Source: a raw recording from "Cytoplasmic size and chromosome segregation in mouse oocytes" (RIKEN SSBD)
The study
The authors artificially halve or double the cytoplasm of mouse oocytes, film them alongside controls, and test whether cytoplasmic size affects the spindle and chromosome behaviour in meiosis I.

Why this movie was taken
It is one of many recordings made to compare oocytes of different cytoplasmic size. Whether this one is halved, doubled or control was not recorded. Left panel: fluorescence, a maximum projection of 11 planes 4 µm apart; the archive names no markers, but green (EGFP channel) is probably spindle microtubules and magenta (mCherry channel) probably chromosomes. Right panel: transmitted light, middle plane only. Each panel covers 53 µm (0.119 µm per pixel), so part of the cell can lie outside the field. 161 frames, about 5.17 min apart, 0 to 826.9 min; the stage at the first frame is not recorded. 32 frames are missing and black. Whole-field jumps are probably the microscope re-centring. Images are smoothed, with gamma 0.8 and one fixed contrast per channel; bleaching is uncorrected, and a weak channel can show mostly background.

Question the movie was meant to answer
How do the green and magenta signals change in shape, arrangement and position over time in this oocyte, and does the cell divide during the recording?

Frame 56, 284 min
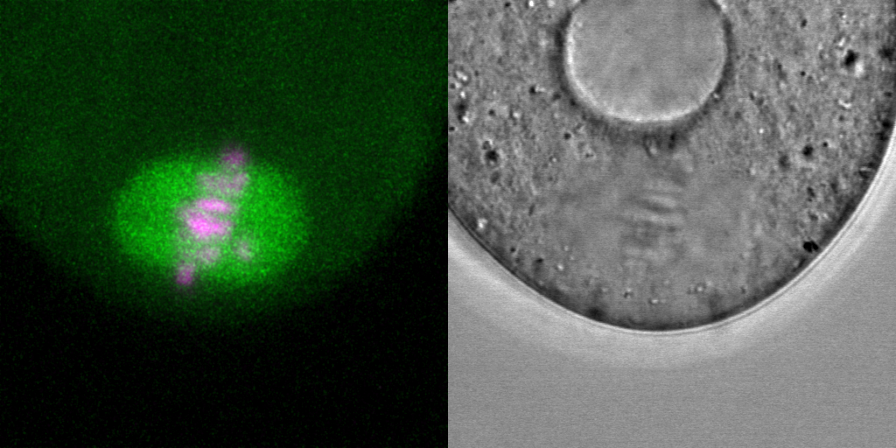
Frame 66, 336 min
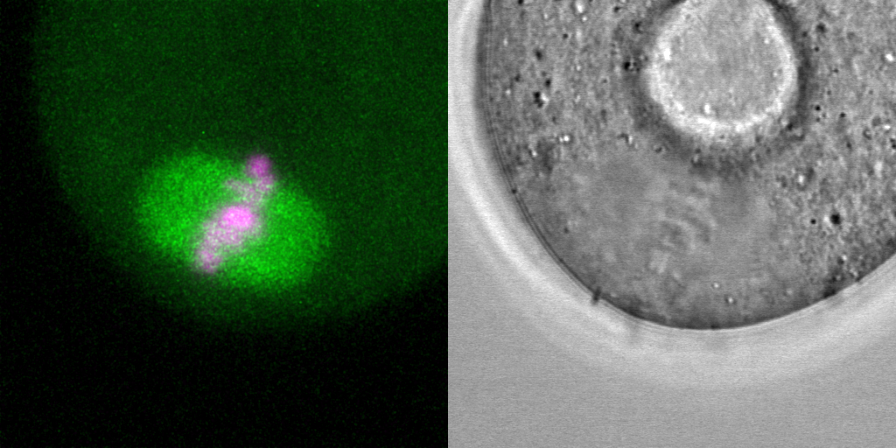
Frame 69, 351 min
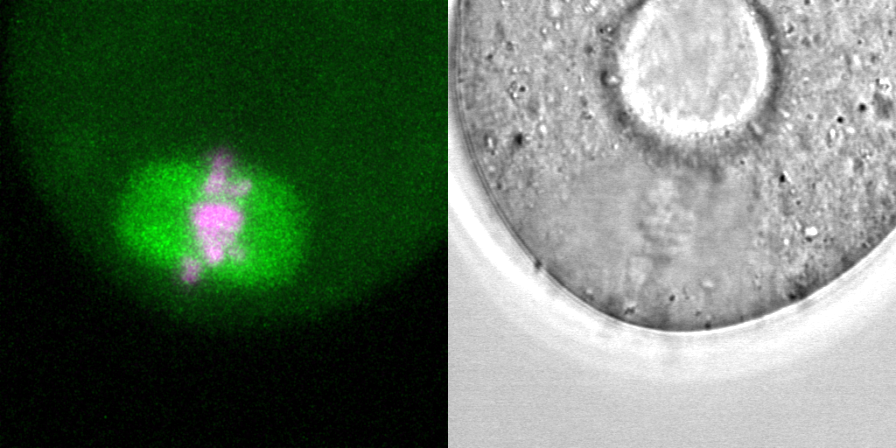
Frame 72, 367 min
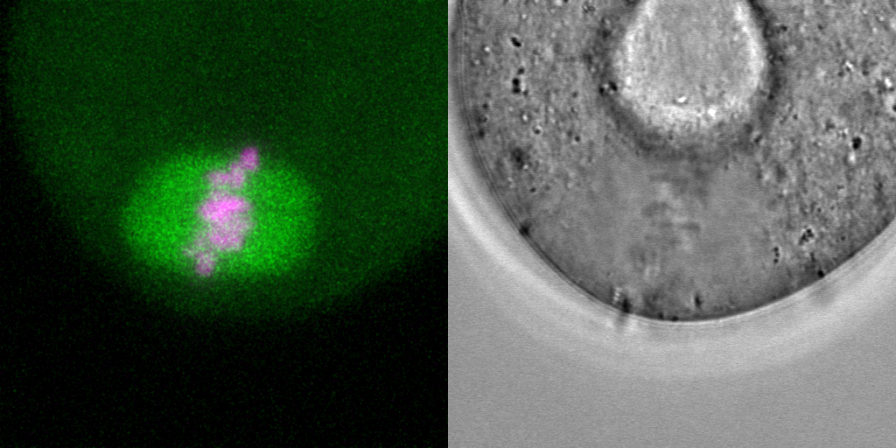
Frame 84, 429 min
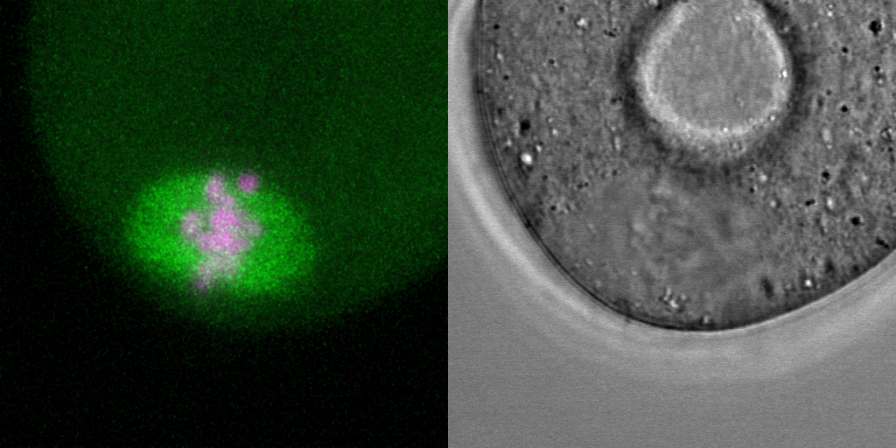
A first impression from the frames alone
The clear sphere may trap the spindle sideways, leaving it free to turn only about the sphere-to-cortex line. Seen: from 212 min on, the spindle sits in the strip between the sphere and the cortex. On the contact sheets the strip is roughly 25 µm wide at 284 min, about one spindle length. The plate's long axis usually points toward the sphere within roughly 25 degrees (212, 377, 543, 563 min; about 30 degrees off at 331 min), so the spindle axis stays across that line even as the sphere-to-spindle direction swings by about 40-50 degrees between 212 and 563 min. The late tip in depth also turns about roughly this line. Inference: in-plane turning, depth tilting and the missing pole-first approach could share one cause, a geometric cage that blocks only the rotation needed to point a pole at the cortex. The notes treated the sphere as a landmark, not a constraint. Known: mouse oocytes normally bring one pole to the cortex before polar body extrusion. Poor cortical contact alone would not necessarily stop homologue separation, so the cage may explain the orientation without explaining the absent anaphase.

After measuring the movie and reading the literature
Sideways egg spindle beside sphere: cage not needed
In one mouse egg the division spindle lies sideways between a large clear sphere and the cell edge for about ten hours, but one of three eggs without a visible sphere lay just as sideways for about two and a half hours and then divided, so a sphere is not needed for this position, though whether it helped here cannot be tested.

What cannot be tested comes first: one oocyte has a sphere, there are no z-stacks, and nothing was perturbed. Any effect of the sphere on the spindle is therefore unproven either way.

What is seen is as the first reader described. In frames 42-128 the spindle lies between a sphere about 18-19 µm across and the nearest cortex, with its axis at a median 82° to the cortical normal and below 45° in 0 of 74 frames. The plate points to within 25° of the sphere in 95% of 62 frames. The strip, 24 narrowing to 21 µm, is about one spindle length.

That the sphere traps the spindle does not follow. The spindle was already at 74-84° in frames 32-38, when the strip was 1.3-3 µm longer than the spindle. Later, whether there is room depends on where the spindle edge is drawn: 36% to 89% of frames. Projected gaps of about 3 µm to the sphere and 5 µm to the cortex remain, but these do not settle contact in depth. The axis follows the sphere, but the sphere and cortical normal turn together (r=0.97), so it could equally be following the cortex or the whole cell.

The reader named sphere-free oocytes in the same sideways state as a refutation. One of three qualifies. L14 shows no sphere in the middle plane; in frames 78-108 its spindle lies at 82°, 11.3 µm from the cortex, against 82° and 11.5 µm here, and it then divides. L9 was sideways only for a time, and L29 was pole-first before dividing. So a sphere is not necessary for the posture, and the posture does not by itself prevent division. L9 did not divide even though it was often pole-toward-cortex.

My preferred cause, ordinary closeness to the cortex, is only moderately supported. It fits published meiosis I spindles (PMC6168559), L14 and late L9, but the trend is absent or weakly reversed in the main movie, L29 and early L9, and cause and effect may run the other way.

In favour of a weaker role for the sphere, this spindle stayed sideways for about ten hours with little slack, whereas sphere-free L9 turned through about 186°. L9 lay farther from the cortex, so this is no matched comparison. Against it, oil droplets in mouse oocytes did not stop on-time division (PMC7054987), although droplet size in meiosis I was not found in the passages read.

The source paper could not be obtained; its abstract and the record mention no sphere.

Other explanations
1. Sphere-cortex cage as sole cause (the reader's view), about 8%. For: strip about one spindle length for hours; 0 of 74 frames pole-first; in frames 105-128 the strip is slightly shorter than the spindle. Against: sideways before the strip narrowed; room in 36-89% of frames by threshold; gaps on both sides; same angle without a sphere in 1 of 3; depth unknown.
2. Sphere helps to hold an already sideways spindle, about 25%. For: little or no slack later; the stay lasted about 10 h against about 2.5 h in L14; sphere-free L9 turned through about 186° in plane over frames 96-200. Against: no contact resolved; L14 stopped because it divided; L9's centre was farther out (about 15-18 µm), so neither is a matched control.
3. Other or unknown causes, about 17%: for example cortical attachment by chromosomes, or prolonged arrest allowing a long stay.
Not exclusive of these: whole-oocyte rotation could give the apparent tracking, since sphere direction and cortical normal turn together (r=0.97). The depth tip 'about the sphere line' is nearly automatic once the axis is perpendicular to that line, so it is not independent support.

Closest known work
Nearest: PMC6168559 (passages opened). Mouse meiosis I spindles near the cortex may be non-perpendicular at anaphase onset, midzone 7.1 µm from cortex (n=14) versus 23.8 µm for perpendicular ones (n=16), and can still divide. Same: sideways MI spindle near cortex. Differs: no sphere, no arrest; most oocytes there began anaphase perpendicular. Left as new: only a single example with a sphere beside the spindle and a long stay without anaphase.
PMC7054987 (passages opened): oil droplets, 5 to almost 30 µm in the prophase I experiments, also followed in meiosis I; 11 of 12 centred before polar body extrusion and oocytes divided on time. Same: large inert sphere in a mouse MI oocyte. Differs: oil, full-sized cells as far as read, no spindle angle in the passages read, MI droplet sizes not found.
PMC8448345 (passages opened): metaphase II spindles are held parallel to the cortex with no obstacle. Differs: meiosis II.
PMC3179692, PMC7341875: seen in search lists only, not opened.

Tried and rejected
- Telling sphere-tracking from cortex-tracking: impossible, references collinear at r=0.97.
- Strip minus length as a verdict on the cage: sign depends on threshold.
- Cortical distance as a general predictor of angle: mixed. Negative in L14 and late L9; weakly positive in the main movie, L29 MI and early L9. A lag test in L9 gave r=-0.41 at +20 frames and -0.17 at zero, exploratory only, not used.
- L9's rotation as proof of the cage: not matched in cortical distance.
- L29 after about frame 71 is after the first division and was excluded; its later bright, blurred patch is not taken as a sphere. First cortex fits were refitted.
- Could projection or excerpting have made the finding? The in-plane angle is measured on a maximum projection and a true 3D angle may differ. Sphere and cortex come from the middle plane, so the strip is not a 3D gap and projected gaps do not prove absence or presence of contact. The 32 black frames, bleaching and re-centring do not produce the angle, which is measured within each frame.

